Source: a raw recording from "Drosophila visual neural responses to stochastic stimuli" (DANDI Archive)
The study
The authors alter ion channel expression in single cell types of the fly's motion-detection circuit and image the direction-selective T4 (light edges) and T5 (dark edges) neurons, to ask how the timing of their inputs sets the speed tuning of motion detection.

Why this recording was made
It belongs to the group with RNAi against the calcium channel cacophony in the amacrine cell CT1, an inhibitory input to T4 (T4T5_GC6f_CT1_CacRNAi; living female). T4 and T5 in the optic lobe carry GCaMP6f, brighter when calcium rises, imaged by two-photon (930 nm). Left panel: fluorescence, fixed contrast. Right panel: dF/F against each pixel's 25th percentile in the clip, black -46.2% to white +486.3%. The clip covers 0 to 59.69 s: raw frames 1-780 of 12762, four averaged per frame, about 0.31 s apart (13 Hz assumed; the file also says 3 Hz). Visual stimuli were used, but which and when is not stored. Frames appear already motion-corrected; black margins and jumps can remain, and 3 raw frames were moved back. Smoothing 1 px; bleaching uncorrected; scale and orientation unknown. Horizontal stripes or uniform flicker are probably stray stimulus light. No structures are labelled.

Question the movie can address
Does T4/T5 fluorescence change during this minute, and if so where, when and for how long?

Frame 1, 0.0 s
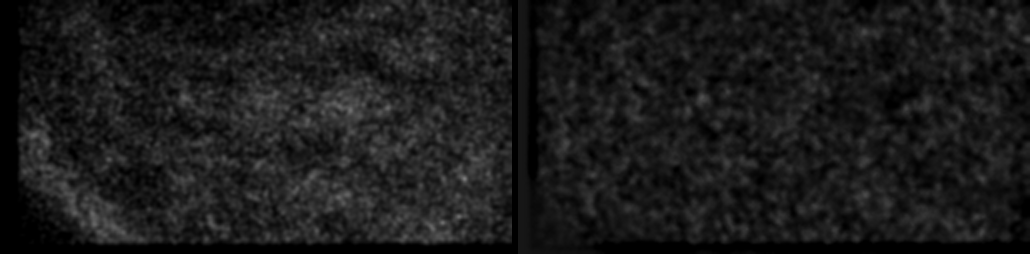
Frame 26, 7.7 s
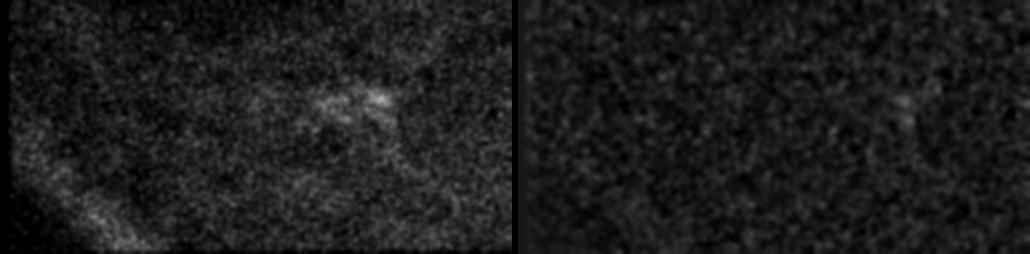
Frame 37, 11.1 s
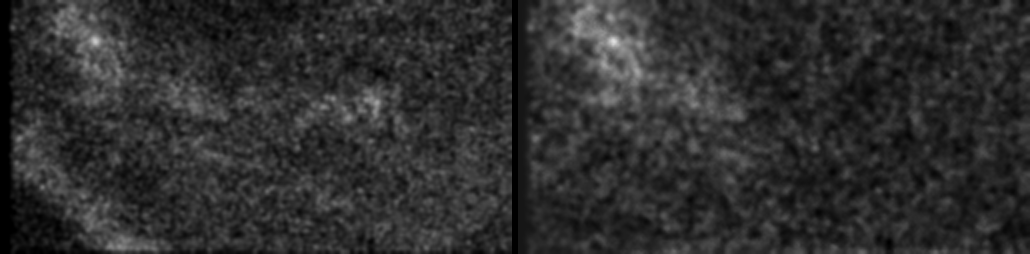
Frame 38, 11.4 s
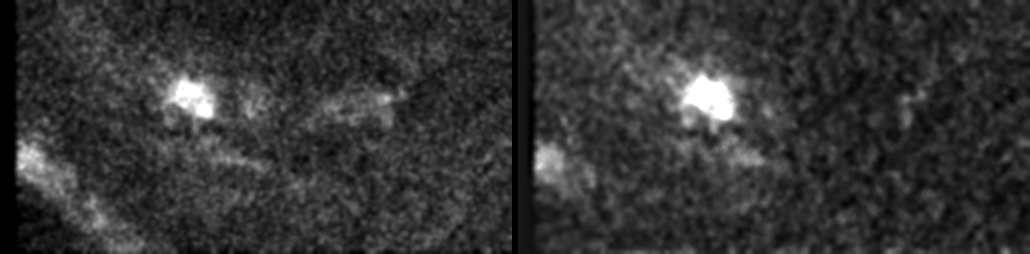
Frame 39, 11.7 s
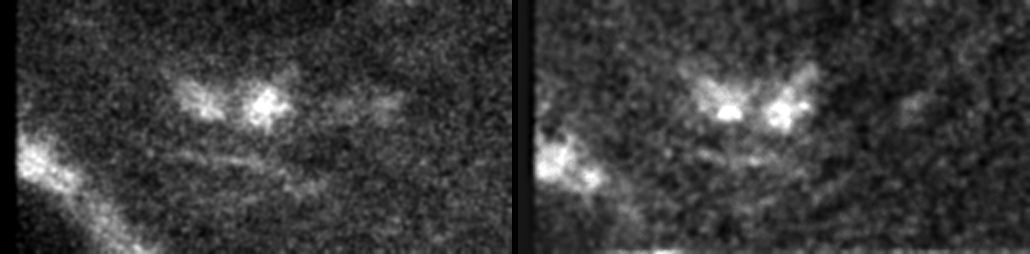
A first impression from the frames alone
Standing GCaMP6f signal in one cluster is high in probable darkness and low in probable light, repeatedly. Seen: the cluster is compact and bright at about 2.5 to 8, 25 to 33 and 49 to 57 s, but diffuse and dim at about 16 to 21 and 38 to 45 s, when the even background is high. Notes found that the change remains after subtracting added light, while surrounding tissue and the band stay nearly constant. Inference: tonic calcium follows luminance here, through tonic dark drive, inhibition in light or altered CT1 output. Its confinement to one cluster is unexplained. Stimulus-locked brain movement is the main rival, because the cluster also sharpens and blurs.

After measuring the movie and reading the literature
One fly visual-neuron arbour stays active in dark
In one of six fly recordings, a small branched nerve ending and the thin fibre joined to it stayed bright with calcium signal during three probably dark periods and dimmed in the two probably bright periods between them, while nearby tissue did not change.

What is missing comes first: there is no stimulus record, calcium-independent channel, z-stack or cell-type test. The claim rests on one arbour in 1 of 6 movies, over three dark and two light plateaus.

The movie alternates between background levels of about 80 and 140 raw units; all six movies share the cycle. The simplest reading, an inference, is stray light from a screen that moving edges turn bright and then dark.

The first reader's observation holds. Net of stray light the central cluster reads 158, 97, 240, 86 and 203 in successive dark, light, dark, light and dark plateaus, while other bright structures stay at 89-95 and bright neighbours within 70 px at 91-97. No same-shaped region among 500 elsewhere differs by more than 3 units, against 107 here. The effect survives regression on shift, time and static structures (111±7), selection on the other cycle, and integration over a wider area.

The tools add a shape. The dark-minus-light map is three spots joined to a thin neurite, each spot dark-high in every epoch. With epoch means removed, spots and neurite still fluctuate together in the dark (r = 0.71; at most 0.48 in 211 boxes elsewhere) but not in light (0.07). This suggests one neuron or very few, and would explain why only one cluster is affected.

Measurements against a pure luminance signal: dark levels differ widely, the signal starts low and dips near 6 s, and the highest dark epoch follows an OFF-edge peak. A 1.05 px local offset in the second light epoch leaves room for small movement, although the first light epoch shows the same dimming with 0.3 px. A z-shift confined to this structure is not excluded. Frame averaging and smoothing could not create the pattern. Only the first 780 of 12,762 raw frames were seen.

Cell type and cause are untested. T5 fits the label and sign, but published T5 calcium shows no significant decrement to ON bars, while its input Tm9 does, and Mi9 is active in darkness. An off-target OFF-sustained cell is a serious rival. Nothing links this to CT1: neither of two other knockdown flies shows it clearly, though fields differ.

The source paper could not be opened. Sustained dark activity is established in several fly visual neurons, so this is a well-measured single case of a known kind, important only if the arbour proves to be T5.

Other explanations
1. Brain movement or defocus: about 0.06. For: shifts of up to 6 displayed px during edges and a 1.05 px local offset in L2. Against: L1 has only a 0.3 px offset and the same dimming; bright neighbours within 70 px stay at 91-97; the tissue pattern correlates as well between light and dark (0.76-0.80) as between the light epochs (0.77), though dark pairs are higher (0.84-0.85). Dark pairs being higher is expected from lower shot noise but also from a small z-shift, so it is not decisive.

2. Stray-light arithmetic, clipping or gain loss: about 0.03. The corner trace is clipped in the dark (27-60% zero pixels), so dim-tissue median and local surrounds were used. Structures of similar brightness stay constant.

3. Slow decay of edge responses: about 0.1. For: D2 follows an OFF peak at 24.6 s and is the highest epoch; light levels drift down for several seconds after ON edges. Against: signal lasts 7-8 s in the dark, and D3 rises with only a small OFF peak (216 against 373).

4. CT1 cacophony knockdown as the cause: about 0.1. Counted against: 1 of 3 knockdown flies, one arbour. Needs matched controls; cannot be run here.

5. A non-T4/T5 cell labelled by the driver: about 0.25-0.3. Neither shown nor excluded.

6. Spontaneous state changes coinciding with two cycles: about 0.05. The unequal dark levels and the 6 s dip show that some variation is not luminance.

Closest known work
Nearest: PMC8371135 (opened by passage). Tm9, an input to T5, has sustained OFF responses and calcium decrements to ON. Same sign and sustained character, different cell type. It reports no significant negative calcium responses to ON bars in T5 even on a dark background. What is left as new is only that a sustained dark-high state appears in one arbour of a T4/T5-labelled fly; it would differ from that paper only if the arbour were T5.

PMC8891015 (opened by passage): Mi9 is continuously active in darkness and stops with light, by electrode, in an input to T4. Same sign, different cell and method. T4 is clamped by glutamate in the dark, which argues against T4 here.

PMC11450186 (opened by passage): luminance-sensitive L3, luminance-invariant T4/T5 contrast responses; not standing fluorescence.

PMC13211874 (opened by passage): T4/T5 with 5 s full-field ON and OFF flashes and C2/C3 block. Its Figure 5 may show T5 dark plateaus; not viewable, so prior publication is possible.

PMC6917495 (opened by passage): T5 voltage, baseline-subtracted and typically stable; no dark calcium plateau in the passages read.

PMC8967382, PMC10882054 (not opened): luminance pathways, Tm9 variability.

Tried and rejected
- Tissue-free corner as light reference: clipped in the dark.
- Whole-field offset maps in rec_15982385, rec_15983107 and rec_15983234: dim "dark-high" patches from overestimated offset or motion. High-pass maps with epoch agreement left only the 121 px patch.
- Light-high pixels in the main movie: -25 and -22 in the selecting cycle, -3 and -1 in the other.
- Right edge of rec_15982253: single pixels under the first criterion, none under the stricter one.
- The pooled correlation of 0.90 within dark is inflated by differences between epochs; it falls to 0.71 with epoch means removed.
- Processing: the clip averages 4 raw frames, smooths by 1 px and uses stored motion correction. Averaging and smoothing cannot make a dark-high state in one traced arbour; residual z-motion in one plane could contribute. The change panel was not used. The clip is 780 of 12,762 raw frames, so later persistence is unknown.
- Cell type from shape: not possible without scale or orientation.

